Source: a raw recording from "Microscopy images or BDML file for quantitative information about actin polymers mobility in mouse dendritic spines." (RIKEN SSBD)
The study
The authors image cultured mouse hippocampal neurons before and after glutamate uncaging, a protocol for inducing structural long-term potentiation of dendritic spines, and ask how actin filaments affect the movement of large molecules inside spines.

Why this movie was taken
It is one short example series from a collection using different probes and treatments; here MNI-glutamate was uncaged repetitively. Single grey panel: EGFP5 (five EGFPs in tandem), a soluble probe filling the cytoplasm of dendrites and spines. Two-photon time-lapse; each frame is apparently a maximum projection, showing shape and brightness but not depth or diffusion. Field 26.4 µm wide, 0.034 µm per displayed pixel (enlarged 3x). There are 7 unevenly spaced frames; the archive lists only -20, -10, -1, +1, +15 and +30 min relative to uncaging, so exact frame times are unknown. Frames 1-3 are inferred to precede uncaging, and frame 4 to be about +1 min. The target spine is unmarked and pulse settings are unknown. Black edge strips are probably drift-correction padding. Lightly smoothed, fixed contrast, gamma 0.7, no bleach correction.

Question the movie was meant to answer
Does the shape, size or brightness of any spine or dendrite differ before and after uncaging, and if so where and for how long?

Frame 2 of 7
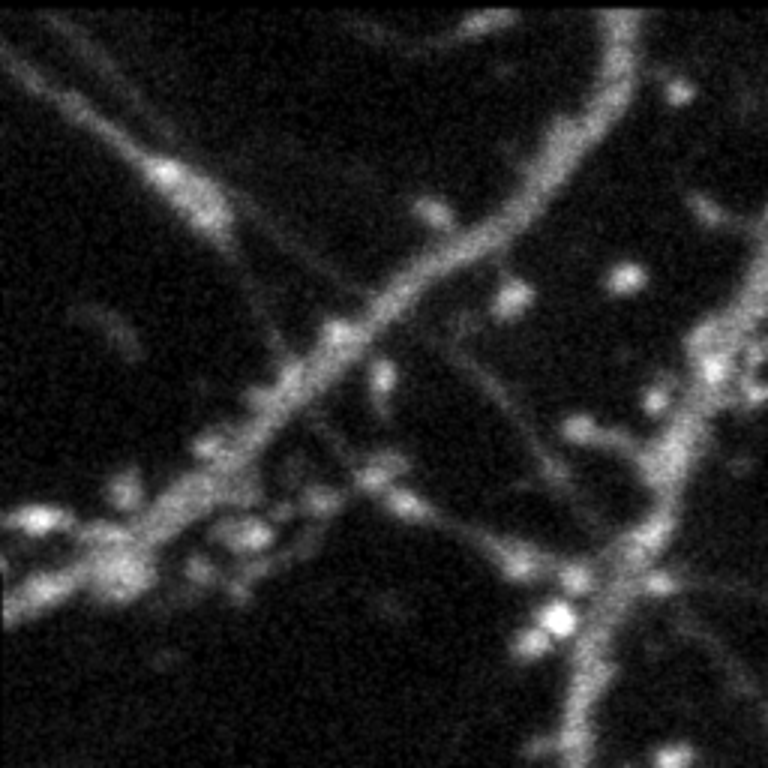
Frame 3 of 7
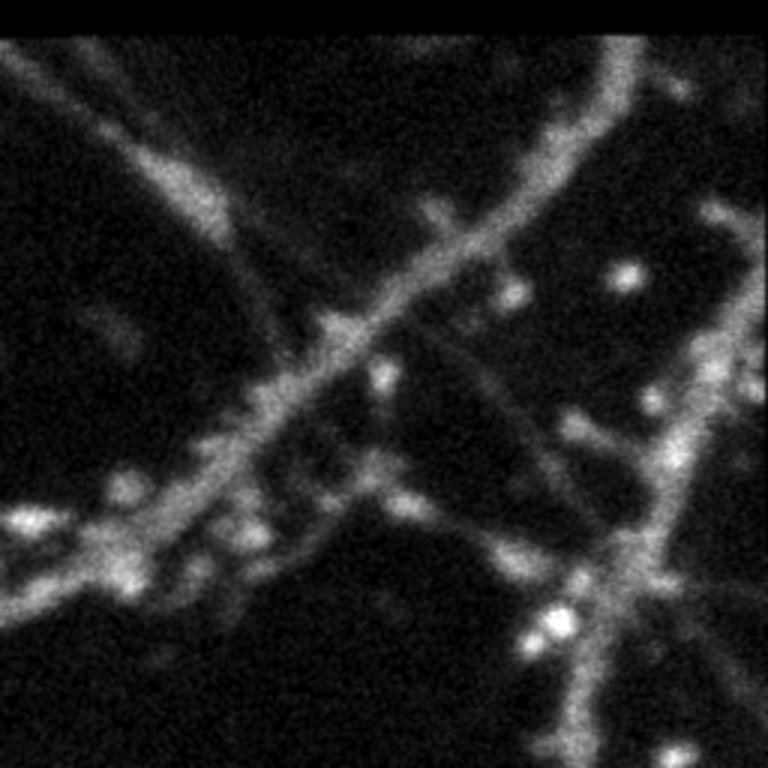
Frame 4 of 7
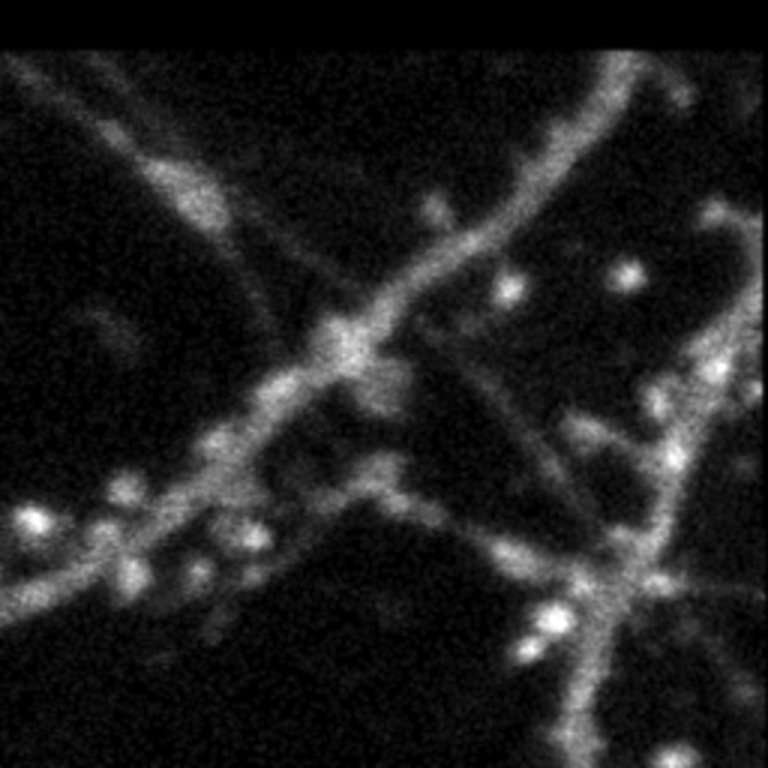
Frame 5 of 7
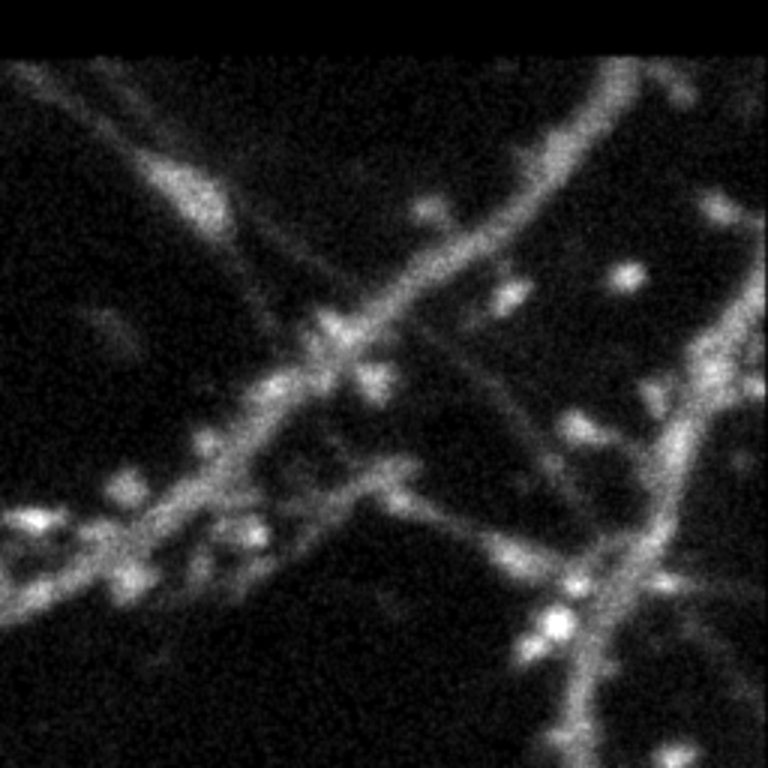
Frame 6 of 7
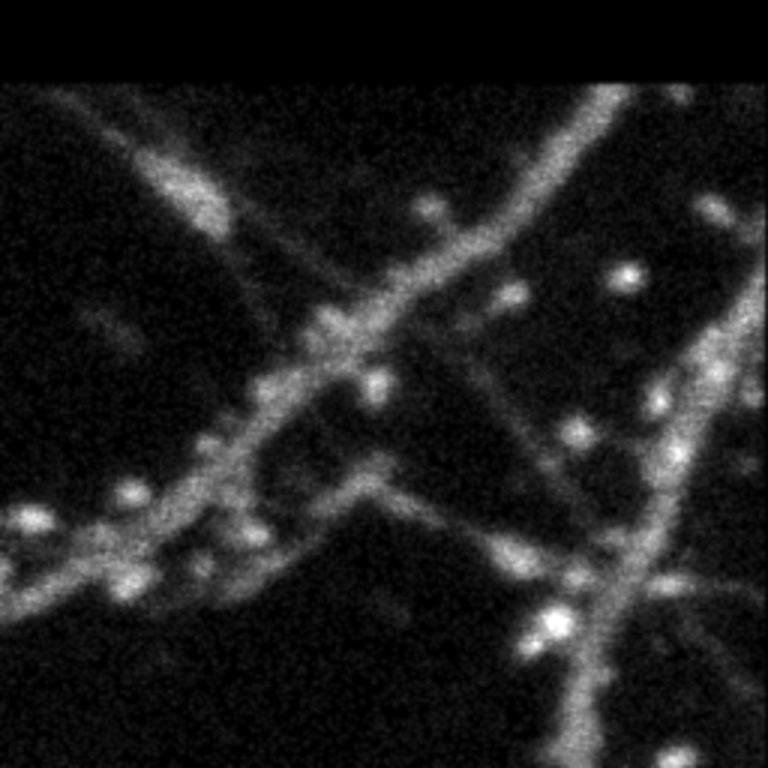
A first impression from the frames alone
The swollen head takes a wide, dim, fan-like form, then gathers back into a compact bright head. In frame 4 the head spreads from about 0.8-0.9 to about 2 µm. Its peak falls to roughly a third while total signal on that side of the shaft rises by about half (notes). In frame 5 it is again compact, angular and bright. A spine inflating as a sphere should stay bright in a volume-filling probe, so this form looks flattened or poorly filled. Established: rapid spine growth is driven by branched actin, which elsewhere can build thin sheets. Inference: the head may briefly become a lamella-like sheet, or dense new actin may slow or exclude the bulky EGFP5. The second reading bears directly on the study's question. Motion between depth slices, or a smeared head in the projection, could also lower the peak.

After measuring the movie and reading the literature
Stimulated spine briefly spreads into a dim fan
In the first picture thought to follow glutamate release, one synaptic bump on a nerve-cell branch appears as a wide, dim fan instead of a bigger, brighter ball, and by the next picture it is again compact and bright; this was seen clearly in one spine here and in a related form in one other movie.

The decisive tests are missing: there is no depth stack, small co-fill or actin label, and no simulation of combined movement. What follows rests on one spine in one frame, with a related form in one of three other movies.

Stimulated spines normally swell within a minute or two. In a cell filled with a soluble fluorescent protein, a head that swells like a balloon should become wider and brighter. The spine below the middle of the long dendrite instead becomes wider and dimmer. In the first frame inferred to follow uncaging, its compact head is replaced by a fan. The peak falls to about half (0.34 against 0.60-0.72), not a third. Area above a fixed threshold doubles and summed signal rises by about 45%. In the next frame the head is compact again. Divided by shaft brightness, the rise is 38%, only 13% over the frame before, and the next two frames are back at baseline, so lasting growth is not secure. The median of 47 local maxima is unchanged and isolated spines keep their size, so whole-field focus, bleaching and drift do not explain it. The nearby shaft brightens too.

A simulated projection favours a flat shape: spheres brighten as they grow, whereas a disc 1.8 µm wide and 0.6 µm thick roughly matches the fan's peak, sum and area. Projection or averaging could still have produced it. Jitter within slices reproduces the dimming and much of the signal rise, and drift between slices doubles the area; neither does both, but together they might. The fan's soft edges also fit movement. A deep head turning face-on is possible, and the resting head's unexplained brightness makes the thickness indicative only.

In the structured-illumination movie, a spine with ordinary EGFP opens into a translucent polygonal panel and shrinks again, but its core brightens and total signal rises fourfold. As monomeric EGFP also shows a dim panel and total EGFP5 does not fall, exclusion of the bulky probe is not needed, though not ruled out. In the cofilin and CaMKII movies the responding heads stay compact.

The observation is confirmed, a sheet is the best-supported reading at about 60%, exclusion is weak, and an actin cause is untested. The source paper could not be read. The nearest paper opened reports a large transient volume increase and lasting concave head surfaces; the passages read describe no transient sheet. What remains new is this brief shape, a candidate in 2 of 4 movies.

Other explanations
1. Movement of this head during acquisition, smeared by averaging and projection. About 20%. For: simulated within-slice jitter lowers the peak from 0.87 to 0.36 and raises the sum from 0.48 to 0.65, close to what is measured; slice-to-slice drift doubles both area (0.83 to 1.77 µm2) and sum (0.48 to 1.02); the fan's edges are soft. Against: jitter alone hardly widens the head (0.90 µm2) and drift alone keeps the peak, so both would be needed together, a combination not simulated; isolated spines are not smeared.

2. A head deep along the optical axis that tilts to lie face-on, with little new volume. About 12%. For: baseline head brighter than the shaft; projection undercounts deep objects; the shaft-normalised sum returns to baseline in frames 5-6. Against: unnormalised sum stays raised. It also implies a flat shape.

3. EGFP5 slowed or excluded by dense actin as the main cause of dimming. About 5%. For: no co-fill, so concentration and thickness cannot be separated. Against: total EGFP5 signal does not fall, and monomeric EGFP also shows a dim panel. A partial contribution is possible.

4. New protrusion or swollen shaft overlying the head. About 3%. For: shaft strip brightens. Against: an overlay cannot lower a maximum projection, and the compact peak is gone.

Whole-field bleaching, defocus, drift and display scaling: not supported.

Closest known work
Nearest opened: PMC6427002 (passages), Kashiwagi et al. 2019, authors including Obashi and Okabe. Same: cultured hippocampal neurons, uncaging, large transient volume increase then a plateau, non-spherical heads by 3D-SIM. Differs: stresses lasting concavity; no transient sheet in the passages read and no hit for 'lamell'; figures not seen. What is left as new: a brief sheet-like form at the first post-uncaging time point, in one two-photon and one SIM spine.

PMC5011767 (passages), Noguchi et al. 2016: early enlargement at 1-2 min needs cofilin phosphorylation. Same timing; no sheet form in the passages read.

PMC9895827 (passages), review: spinules after uncaging, peaking at 4 min (Ueda and Hayashi 2013, as cited). Early head protrusions, but finger-like.

PMC3022016 (passages): actin PALM of cup- and mushroom-shaped heads changing over time; no uncaging passage returned.

PMC2771285 (passages): lamellipodia there are of fibroblasts. PMC6123351 and PMC10079905 (passages): reviews; no lamella-like spine in the passages read.

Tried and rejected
Bleaching, drift, whole-field defocus and saturation: not supported. Isotropic swelling of a uniform sphere: predicts brightening. Jitter alone and drift alone: neither reproduces both dimming and widening; both together were not simulated. Edge widths come from a crude automatic measure on a sloping plateau, but they go against a crisp sheet and are reported. A claim of lasting enlargement was dropped because shaft-normalised sums do not support it in frames 5-6. mCherry heads in the other two movies were judged by eye only. Two searches failed because the allowance was spent, so absence from print is weakly tested.

